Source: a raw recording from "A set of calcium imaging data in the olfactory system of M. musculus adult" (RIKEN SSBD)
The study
In vivo two-photon GCaMP imaging of the adult mouse olfactory system (sensory neuron cell bodies, their axon terminals in glomeruli, and mitral/tufted cells), made to compare activity during nasal airflow and during odors at several dilutions.

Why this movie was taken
It is one of many odor trials, not chosen for what it shows, and may be uneventful. A living, tracheotomized mouse expresses the calcium sensor GCaMP3 (brighter when calcium rises) in olfactory bulb mitral/tufted cells, probably dendrites in glomeruli (inferred). Odor: valeraldehyde 1:100 (inferred from the file label) for 12 s; onset at about 55 s, so end near 67 s, is inferred, not recorded. Artificial sniffing, one cycle per 0.6 s (inferred). Both panels show the same 290 x 24 µm strip, 0.66 µm per pixel. Top: fluorescence, lightly smoothed. Bottom: dF/F against the 48-53 s mean, 4 µm blur: black no change, red +30%, yellow +80%, white +150% or more, blue -25%, cyan -50%. 252 frames, 0.111 s apart, each the mean of 3 scans, cover 48.0-75.8 s of an 81 s recording. Motion and bleaching are uncorrected; detector offset is not subtracted, which affects dF/F size.

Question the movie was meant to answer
Does calcium signal in this strip change around the odor period or with the sniff cycle, and if so where, when and in which direction?

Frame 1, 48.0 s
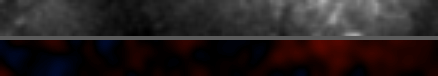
Mitral and tufted cells, the output neurons of the olfactory bulb, are at rest here, about 7 s before the expected odor. Each usually sends one apical dendrite into a single glomerulus, where its tuft receives glutamate from the axons of sensory neurons that share one odorant receptor. Spikes and synaptic input let calcium into the dendrites; at body temperature GCaMP3 brightens within about 0.1 s and releases calcium over roughly 0.2 s (PMC4630588), just fast enough to follow a 0.6 s sniff. Local periglomerular and short-axon cells inhibit these tufts, so a glomerulus can respond to odor with either a rise or a fall.

The strip probably crosses at least two glomerular neuropils: a brighter one with streaks that look like dendrites, and a fainter one near the opposite end, with dim tissue between them. Resting brightness reflects sensor expression and tissue depth as well as calcium, so it does not rank their activity.

The brighter neuropil sits slightly above its own 48–53 s mean, by about 5% overall and up to 10% along the streak, while the rest shows a weak mixture close to noise. That mild elevation could be spontaneous or airflow-driven activity, since sensory neurons can respond to the mechanical force of air, but a single frame cannot separate these from tissue movement. Valeraldehyde will test which tufts its receptors drive or suppress.

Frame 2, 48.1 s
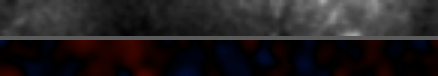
The mitral and tufted dendrites still look to be at rest, with no calcium event that carries across these two frames. The brighter neuropil has lost its roughly 5% elevation and returned to its own mean within 0.11 s. GCaMP3 releases calcium at about 5 per second at body temperature (PMC4630588), so a little over half of a calcium signal should survive one frame. So complete a loss hints at a small tissue shift or scan-to-scan fluctuation, but a 5% change is too near the noise for one step to exclude ending activity.

A similarly weak rise, about 4%, now sits over the dim tissue beside the fainter neuropil, where few detected photons make dF/F especially unsteady. Airflow-driven input at the 0.6 s sniff cycle remains possible, but it would have to recur in the same tuft over several cycles.

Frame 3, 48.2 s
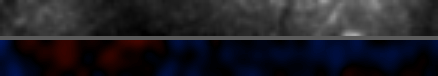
The mitral and tufted dendrites still show no distinct calcium event. The brighter neuropil has gone from about 5% above its mean, to its mean, to about 3% below it in 0.22 s. GCaMP3 could fall by more than half in that time, so waning calcium is as possible as tissue movement; a drop this small and diffuse is no evidence that local interneurons are inhibiting the tuft. The mean used as reference itself contains whatever rhythm the tissue has, so a value just below it may simply be the low side of that rhythm.

The weak rise near the fainter neuropil has lasted a second frame but moved, from the dim flank to about 3% over part of the neuropil. Low-level spontaneous or airflow-driven input remains possible there, although a change this small and shifting fits photon noise at least as well. These frames span only about a third of a sniff cycle, too little to test for rhythm.

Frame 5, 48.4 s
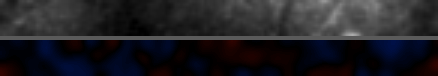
The mitral and tufted dendrites remain at rest, with a small dip that belongs mainly to the brighter neuropil. At about 48.3 s it falls to roughly 6% below its mean, deepest along the dendrite-like streak (8–10%), and it has largely recovered 0.11 s later. The fainter neuropil and the dim tissue between drop only about 2%, within their noise. A dip this local could come from calcium ebbing in one glomerulus or from a dendrite moving slightly out of the focal plane. The streak loses contrast during the dip, but that does not choose between them: a dendrite holding less calcium also stands out less from its surroundings.

The weak rise over the fainter neuropil has broken up into small, mixed falls and rises, so its two-frame persistence, which I had taken as possible low-level input, was more likely noise. Less than one sniff cycle has passed, so airflow coupling remains untested.

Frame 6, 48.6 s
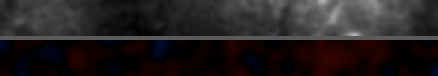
The mitral and tufted dendrites show no distinct calcium event, but the brighter neuropil is again mildly above its mean, by about 3–5% and most along the dendrite-like streak, after sitting near it 0.11 s earlier and about 6% below it at 48.3 s. The fainter neuropil and the dim tissue between stay within about 1% of their means.

This return comes about 0.56 s after the similar elevation at 48.0 s, close to one sniff cycle, with the low halfway between. Airflow-driven sensory input to this tuft is therefore worth keeping open; in other mice, airflow alone drives the sensory axons of about half the glomeruli (PMC13116878). One recurrence could still be chance. The streak stands out more clearly again, which could mean that it holds more calcium or that it has returned to the focal plane; the bright spot at the strip's margin has kept its place throughout.

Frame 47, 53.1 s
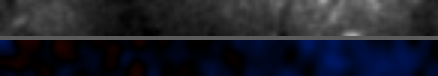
The mitral and tufted dendrites hold the same resting state as 4.5 s earlier, but the brighter neuropil now shows a clear rhythm at the sniff rate, about 2 s before the expected odor. It swings by roughly 4–5% either side of its mean once every 0.6 s: in the last cycle from 6% below at 52.5 s, to 4% above at 52.8 s, and back to 6% below now. Airflow-driven sensory input would produce such a rhythm, and a fall of this size in 0.3 s is within GCaMP3's reach. The streak carries the largest swing, and its slight loss of contrast at the lows fits either less calcium or a small loss of focus, so sniff-linked movement remains possible.

The fainter neuropil keeps the same period with about half the swing, but peaks nearly 0.2 s later, dipping to about 4% below its mean at 52.8 s and rising to 4% above at 53.0 s. Different airflow timing in two glomeruli would explain this; baseline sniff timing also differs between tufted and mitral cells (PMC7378796). A tilting tissue surface could also do it. The present low is one phase of the rhythm, not evidence of inhibition.

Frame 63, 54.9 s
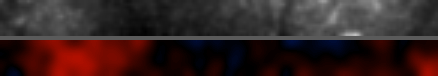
The mitral/tufted dendrites in the fainter neuropil may be starting to respond to odor. Their GCaMP3 signal dips to about 3% below its mean at 54.5 s, recovers by 54.8 s, then jumps to roughly 15% above it at 54.9 s, and over 20% at its core, several times its resting swing. The rise fills much of this neuropil and spreads into the dim tissue beside it, while most of the brighter neuropil stays near its mean. The steep rise suits newly driven glutamate release from sensory axons, and onset near 55 s is only inferred, so odor could already have arrived. One frame cannot exclude movement; a calcium response should outlast it. Tissue at the strip's opposite end, beyond the brighter neuropil, also rises by about 10%, with no rise to match in the neuropil next to it, so it may belong to another glomerulus.

The brighter neuropil's resting rhythm has continued, low at 54.3 s and about 6% up at 54.5–54.6 s. That low comes two sniff cycles after the one at 53.1 s, which strengthens the case for sniff-timed modulation, though movement at the same rhythm could still contribute.

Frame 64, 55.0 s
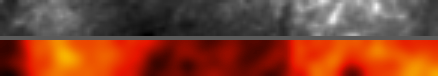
Mitral/tufted dendrites in both neuropils now appear to be responding, probably to valeraldehyde. The fainter neuropil has gone from roughly 15% to about 50% above its mean, and above 60% in places, so its earlier rise was the leading edge of a larger one. The brighter neuropil follows one frame later, jumping from near baseline to roughly 40%. This rise stops sharply at the dark gap bordering the neuropil, and the tissue between the two gains only 10–20%, perhaps partly out-of-focus light. Such confinement suits sensory axons releasing glutamate within separate glomeruli and depolarizing the tufts, which admits calcium. At this fairly high concentration, an aldehyde commonly recruits several glomeruli; the tissue at the strip's end, which began to rise with the fainter neuropil, has reached about 45% and may be a third.

The 0.11 s lag could mean different input latencies, but it is only one frame. The patch around the marginal bright spot rises less, by about 20%, so it is a less responsive structure or has shifted slightly. Movement is unlikely to explain gains nearly ten times larger than the resting swings in both neuropils.

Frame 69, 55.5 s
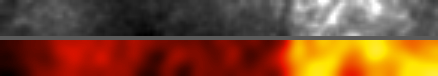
The mitral/tufted dendrites of the two presumed glomeruli now diverge, which supports a real, glomerulus-specific calcium response. In the brighter neuropil, GCaMP3 climbs to roughly 85% above its mean by 55.2 s, slips to about 55% at 55.4 s and recovers to nearly 70% at 55.5 s, so its input probably continues. The fainter neuropil peaks at about 55.1 s, then falls to 15–25% within 0.4 s. Its tufts probably received a brief burst of glutamate, perhaps on one sniff, after which calcium cleared; periglomerular inhibition could have shortened it. The tissue between rises to about 30% and falls with the fainter neuropil, as other processes or out-of-focus light might.

The streaks largely keep their shape while brightening, so refocusing cannot explain most of the gain. The brighter neuropil's dip builds over two frames and is about three times its resting swing, so calcium falling between two sniffs fits it better than movement. The patch at the marginal spot persists and now rises by about 40%, so it is probably a less responsive structure rather than tissue that had shifted.

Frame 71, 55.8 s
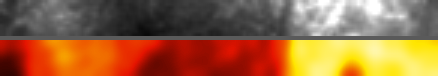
The mitral/tufted dendrites in both presumed glomeruli take a second step up, probably because the next sniff brings another volley of sensory input. The fainter neuropil climbs from 15–25% to roughly 40% above its mean at 55.6 s and 45–50% at 55.8 s. Its first rise began near 54.9 s, so the interval is close to one 0.6 s cycle. The dip I attributed to a brief burst now looks more like a trough between sniffs than the end of the response, and the brighter neuropil's dip at 55.4 s probably has the same cause.

The brighter neuropil reaches about 100%, above its first peak. Its calcium, or GCaMP3's slow release of it, probably carries over so successive volleys add, whereas the fainter tufts start again from nearer baseline. The streaks brighten in place, although sniff-linked movement could still exaggerate the swings a little. The patch at the margin rises and falls with its surroundings but reaches only 50–55%, which fits a less responsive structure or light from its neighbors. Two cycles suggest sniff locking but do not establish it.

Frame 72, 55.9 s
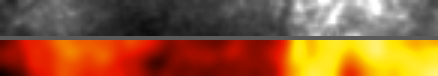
The mitral/tufted dendrites in both presumed glomeruli remain strongly active but slip from their second peak, as they would if this sniff's glutamate volley is waning and calcium is starting to clear. The brighter neuropil falls from about 100% to 80–85% above its mean and the fainter one from roughly 46% to 40%, while the tissue between loses only about 3%. The first peak, near 55.1–55.2 s, was also followed by a decline, so the timing fits another trough in the 0.6 s cycle. If so, a third rise should begin around 56.1–56.2 s.

As a share of total fluorescence, this one-frame drop in the brighter neuropil, nearly 10%, is larger than any at rest, and the tissue at the strip's end loses much less, so falling calcium is likelier than a shift of the whole field. The diagonal streak is as sharp as before, which also argues against defocus. GCaMP3 can lose this much in 0.11 s. The less responsive patch at the margin dims with its surroundings.

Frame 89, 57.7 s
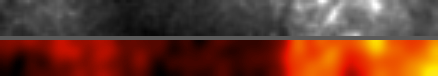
The mitral/tufted dendrites are still being driven, but more weakly, although the odor should last until about 67 s. Rises have come on every sniff, peaking at 56.3, 57.0 and 57.5 s, the first of them when I predicted. The brighter neuropil's latest peak averages about 73% above its mean, down from 100%, and its trough has sunk from about 54% to 39%. The fainter one now cycles between about 5% and 25%, having peaked near 50%, so its tufts lose proportionally more. Sensory neuron adaptation, depressed glutamate release or periglomerular inhibition could each do this; where glutamate and calcium were imaged together, such adaptation was shared by both signals, pointing to the input (PMC8059884).

Both neuropils rise together from about 57.3 s, the fainter one reaching its peak a little later, whereas at rest it trailed by nearly 0.2 s. The brighter one falls from 73% to 46% within 0.22 s, a rate GCaMP3 allows once calcium drops. A swing of over 30 points is about three times that at rest, so movement is at most a minor part of it, and sniff-driven input is the likelier source.

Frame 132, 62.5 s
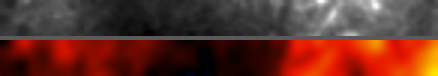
The mitral/tufted dendrites are still being driven about 7.5 s into the presumed odor, but the two glomeruli adapt differently. Over the latest cycle, the brighter neuropil swings from about 16% above its mean at 62.1 s to 48% at 62.3 s, against 39% and 73% near 57.5 s. The fainter one still cycles between about 5% and 23%, so its early decline has levelled off while its neighbor's continues. Local differences in sensory adaptation, transmitter depletion or inhibition could cause this.

The brighter swing is still about 30 points, nearly three times its resting size, although the level beneath it has fallen by more than half. Each sniff therefore still brings a strong volley of input, and movement cannot supply most of it. The fainter neuropil peaks just after the brighter one, by less than half its lag at rest, so odor has brought the two glomeruli closer to the same moment of the sniff.

The dim tissue at the strip's end beyond the brighter neuropil swings from about 45% to over 70%, in step with the fainter neuropil and with less decline than either. It was almost still before odor, so it probably belongs to a third, slowly adapting glomerulus.

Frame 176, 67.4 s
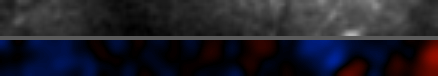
The mitral/tufted dendrites have lost most of their odor-evoked calcium, probably because valeraldehyde input is ending near its inferred offset at 67 s. The last sniff-timed peak comes at about 66.5 s, and by 66.8 s the brighter neuropil is only 10–15% above its mean and the fainter one about 3%. Both then decline to or below baseline by 67.4 s, with no renewed rise near 67.1 s, when the next was due. During odor, each sniff restored the signal, so the missing rise suggests that sensory axons have stopped delivering strong glutamate volleys. The smooth fall, halving in about 0.2–0.3 s, suits calcium clearing and GCaMP3 releasing it.

The diagonal streak drops about 10% below its mean and the fainter neuropil about 6%. Post-odor inhibition or a loss of airflow-driven input could do this, but so could bleaching or drift. The marginal spot, about 7% up, does not share the deficit. Beyond the brighter neuropil, the end tissue falls more slowly, from about 41% to 14%, still above baseline, as slower clearance or fading input in a separate glomerulus would allow.

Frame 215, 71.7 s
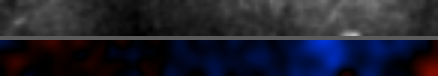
The mitral/tufted dendrites of the brighter neuropil have settled below their pre-odor calcium signal and nearly lost their resting rhythm, about 4.5 s after the presumed odor end. Most of this neuropil stays about 5–10% low and the diagonal streak 10–15%, while its sniff-rate swing has shrunk from 4–5% either side of the mean to about 1% or less. The fainter neuropil is back near its mean and again swings by 2–3%, so its earlier dip was brief.

Uniform bleaching should have dimmed both neuropils, and movement should still rock the brighter one as before. A local loss of airflow-driven input would explain the lower level and the missing rhythm together: sensory neurons or tufts that were strongly driven may stay adapted, or inhibition may linger. It also suggests that much of the resting rhythm was sniff-driven activity. The same deficit and loss of swing follow odor in three repeat trials of this field, each measured against its own new baseline, which makes chance drift unlikely, though a repeatable odor-linked shift in depth is not excluded.

The end tissue fell to about 10% by 67.6 s and now holds near 7%, up to 15% at the very margin.

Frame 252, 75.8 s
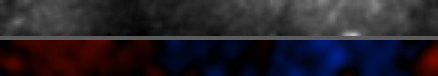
The mitral/tufted dendrites are near rest about 8.5 s after the presumed odor end, with no new odor-sized calcium event, and the brighter glomerulus is only partly recovered. Its neuropil remains about 5% below its pre-odor mean and the streak about 8%, slightly less than just after odor. Its sniff-rate rhythm has begun to return, now about 1.6% either side of the mean against 4–5% before odor: the deficit eases to 2% at 75.6 s and deepens to 6% by 75.8 s. The fainter neuropil moves the other way, from about 6% above its mean at 75.3 s to near it at 75.5–75.6 s and back to 6%, keeping its pre-odor swing and lag.

A slow, parallel recovery of level and rhythm in one glomerulus is what fading adaptation or inhibition of its airflow-driven input would predict. A shift in depth could lower the streak, but would have to spare the rhythm of the other glomerulus. The contrast also strengthens the case that the large, nearly synchronous rises during odor were sensory drive.

The end tissue's remaining elevation, about 7%, has not changed since 71.7 s; persistent weak activity or a small lasting shift could explain it.

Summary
Mitral and tufted cells are the olfactory bulb's output neurons. Sensory axons sharing one receptor excite their dendritic tufts within a glomerulus, calcium enters, and GCaMP3 brightens. This strip probably crosses two glomeruli and the edge of a third at the end beyond the brighter neuropil. From 48.0 to about 54.8 s all stayed near baseline, but the brighter neuropil swung 4–5% either side of its mean every 0.6 s, and the fainter one about half as much, nearly 0.2 s later. The fainter neuropil and the end tissue began a large rise at 54.9 s, and the brighter neuropil followed by 55.0 s. The brighter tufts reached about 85% above their mean at 55.2 s and 100% at 55.8 s. The fainter ones peaked near 55% at 55.1 s and fell within about 2 s to cycles of about 5–25%. Every sniff brought a new rise until about 66.5 s, while the brighter response sank to cycles of about 11–38%. Both neuropils returned to or below baseline by 67.4 s, as expected if sensory glutamate release stopped. Afterward the brighter neuropil stayed about 5–8% low, with little rhythm.

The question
Calcium clearly rises during the odor period, in both neuropils and at the strip's end, and far less in the tissue between. Onset near 54.9–55.0 s and decline near 66.6–67.4 s match the inferred 12 s odor, and three repeat trials of the same field give the same sizes, shapes and order, with onsets between about 54.8 and 55.2 s. Calcium also changes with the sniff cycle. During odor all three sites rise and fall every 0.6 s, by about 20–35 points, roughly three times the resting swing in the brighter neuropil and four times in the fainter one, so uncorrected movement cannot supply most of it. The smaller rhythm at rest is probably airflow-driven in part, because it differs in timing between neuropils and nearly disappears from one after odor, but no sniff trace confirms this. No suppression appears during odor; afterward the brighter neuropil falls modestly below baseline in every trial. Odor identity rests on the file label.

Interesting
First, airflow and odor time the two glomeruli differently. At rest the fainter neuropil lags the brighter by about 0.19 s; during odor the lag shrinks to about 0.04 s, and it widens again afterward, in all four trials. Odor may advance each glomerulus's activity within the sniff by a different amount, or recruit different proportions of tufted and mitral dendrites, whose baseline sniff timing differs (PMC7378796). I am confident in the shift during odor, less in its cause; stopping the airflow, and imaging sensory terminals and tufts separately, would test it.

Second, the three sites adapt differently. The fainter neuropil loses more than half its peak within about 1.5 s and then levels off, the brighter one declines throughout, and the end tissue loses only about a third of its peak. In the brighter neuropil the level midway between peak and trough falls by about two thirds while the swing falls by only about a quarter, so each sniff's volley outlasts the carried-over calcium. Glutamate imaging elsewhere found that such adaptation is usually present in the input to mitral and tufted cells (PMC8059884); pairing glutamate and calcium sensors here would show whether that holds.

Third, after odor the brighter glomerulus is lowered and its resting rhythm drops from 4–5% to about 1% or less, then starts to recover, while the fainter one keeps its own. The repeats do the same. Adapted airflow-driven input or lingering inhibition would explain both changes; a repeatable shift in depth remains possible. Blank trials, and registering against a calcium-insensitive marker, would distinguish them.

